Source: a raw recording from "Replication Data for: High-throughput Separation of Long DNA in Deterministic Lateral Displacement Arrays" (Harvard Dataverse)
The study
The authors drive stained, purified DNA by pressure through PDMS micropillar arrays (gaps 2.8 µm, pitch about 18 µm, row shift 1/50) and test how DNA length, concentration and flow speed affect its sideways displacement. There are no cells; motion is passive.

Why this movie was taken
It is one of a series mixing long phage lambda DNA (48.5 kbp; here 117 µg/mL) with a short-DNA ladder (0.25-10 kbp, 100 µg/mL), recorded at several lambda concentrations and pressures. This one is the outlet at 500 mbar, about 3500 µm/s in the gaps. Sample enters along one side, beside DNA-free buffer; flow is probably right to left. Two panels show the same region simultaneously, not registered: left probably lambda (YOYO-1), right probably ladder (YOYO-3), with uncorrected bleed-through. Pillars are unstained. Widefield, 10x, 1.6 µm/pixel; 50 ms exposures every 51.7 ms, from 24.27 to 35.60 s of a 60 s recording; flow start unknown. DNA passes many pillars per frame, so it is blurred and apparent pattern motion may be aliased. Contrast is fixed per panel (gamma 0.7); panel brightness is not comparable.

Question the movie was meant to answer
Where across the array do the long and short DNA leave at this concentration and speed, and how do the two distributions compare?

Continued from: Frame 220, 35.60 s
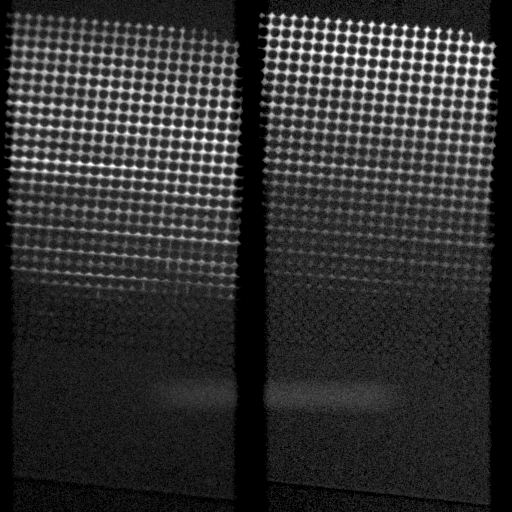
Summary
Pressure drives purified DNA through a tilted pillar lattice. Molecules that behave as small zigzag with the average flow, while effectively larger ones are bumped along the rows. Throughout, presumed lambda extends from the sample-side wall to about four fifths of the way across the roughly 30 rows, densest about a third of the way in, while the ladder peaks at that wall. Because DNA in view is replaced in about 0.15-0.25 s, persistent limits reflect similar exits by successive molecules.

Lambda delivery is unsteady. Its core alternates between gradual decline (25.62, 33.32 s) and a sharp border (26.60, 33.58, 35.60 s), and its enriched segments are carried downstream, about 1.5 mm/s in the core and 2-2.5 mm/s at the edge. Multi-lane parcels enter at 29.29 and 34.20 s, but neighbouring lanes usually fluctuate only weakly together, with no dominant period. The edge wanders over about four rows, mostly within one of its usual place. Focusing into narrow lanes weakens at 30.48 and 34.62 s, when DNA links rows, then recovers. Compact objects, probably tangles, pass beyond the front; another snags at the front at 29.29-29.39 s. Stretched, crowded coils may drive collective instability upstream, but uneven feed remains possible.

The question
The movie answers partly. If the panel assignments are right, lambda leaves farther across on average: it is densest roughly a third of the way across, with a front about four fifths across (24.27, 30.12, 35.60 s). The ladder leaves mainly in the first few rows beside the sample-side wall and falls to half by about 40% of the way across in the same frames. The distributions overlap broadly. Lambda signal at the wall could be undisplaced lambda or ladder bleed-through. The ladder's inner streaks follow lambda's at about 40% of its amplitude, whereas the compact object at 24.48 s gives only about 7%; if that object is YOYO-1-stained lambda, bleed-through is too small, and co-travelling short DNA or dye exchange must contribute. Separation therefore survives at this speed and concentration but looks incomplete; its purity cannot be measured without single-dye controls. In companion recordings of this mixture at 100 and 1000 mbar, streaks move slower and faster in step with the flow and lanes fluctuate by similar fractions, so the unsteadiness is not peculiar to this speed.

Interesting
1. Lambda repeatedly concentrates into lanes and sometimes arrives in parcels spanning several rows (29.29, 34.20 s). This could reflect elastic instability: more concentrated lambda (about 400 µg/mL) forms regular waves in pillar arrays [PMC10893274], though none that regular appear here. The fluctuations are clear; their cause is uncertain. Image the inlet and array simultaneously at shorter exposures, add tracer beads, and vary concentration, speed and viscosity.

2. Compact objects beyond the front either advance about seven pillars per exposure (24.48, 29.44 s) or only one to three (27.22-27.58, 28.72-28.97, 30.37-30.63, 33.21-33.68, 35.19-35.60 s). Pillar snagging could slow tangles without preventing bumping, as could slow fluid near the floor or ceiling. I am sure of the two speeds, less of identity. Track them faster at higher magnification and several focal depths, before and after DNase or filtration, with dye-only controls.

3. DNA links neighbouring rows and forms hooks where focusing fails (32.75, 34.62 s). These segments tend to stay in the same gap for about an exposure or two while lane DNA moves on by about six pillars, so they are held, by hooking on pillars or in slow pockets such as the vortices seen in related arrays [PMC10603618]. Held lambda could exchange between lanes and degrade sorting. The links and their brief stay are visible; exchange is speculative. Follow sparse, differently labelled lambda in unlabelled lambda at the same total concentration, using short exposures, and test whether links precede lane changes.

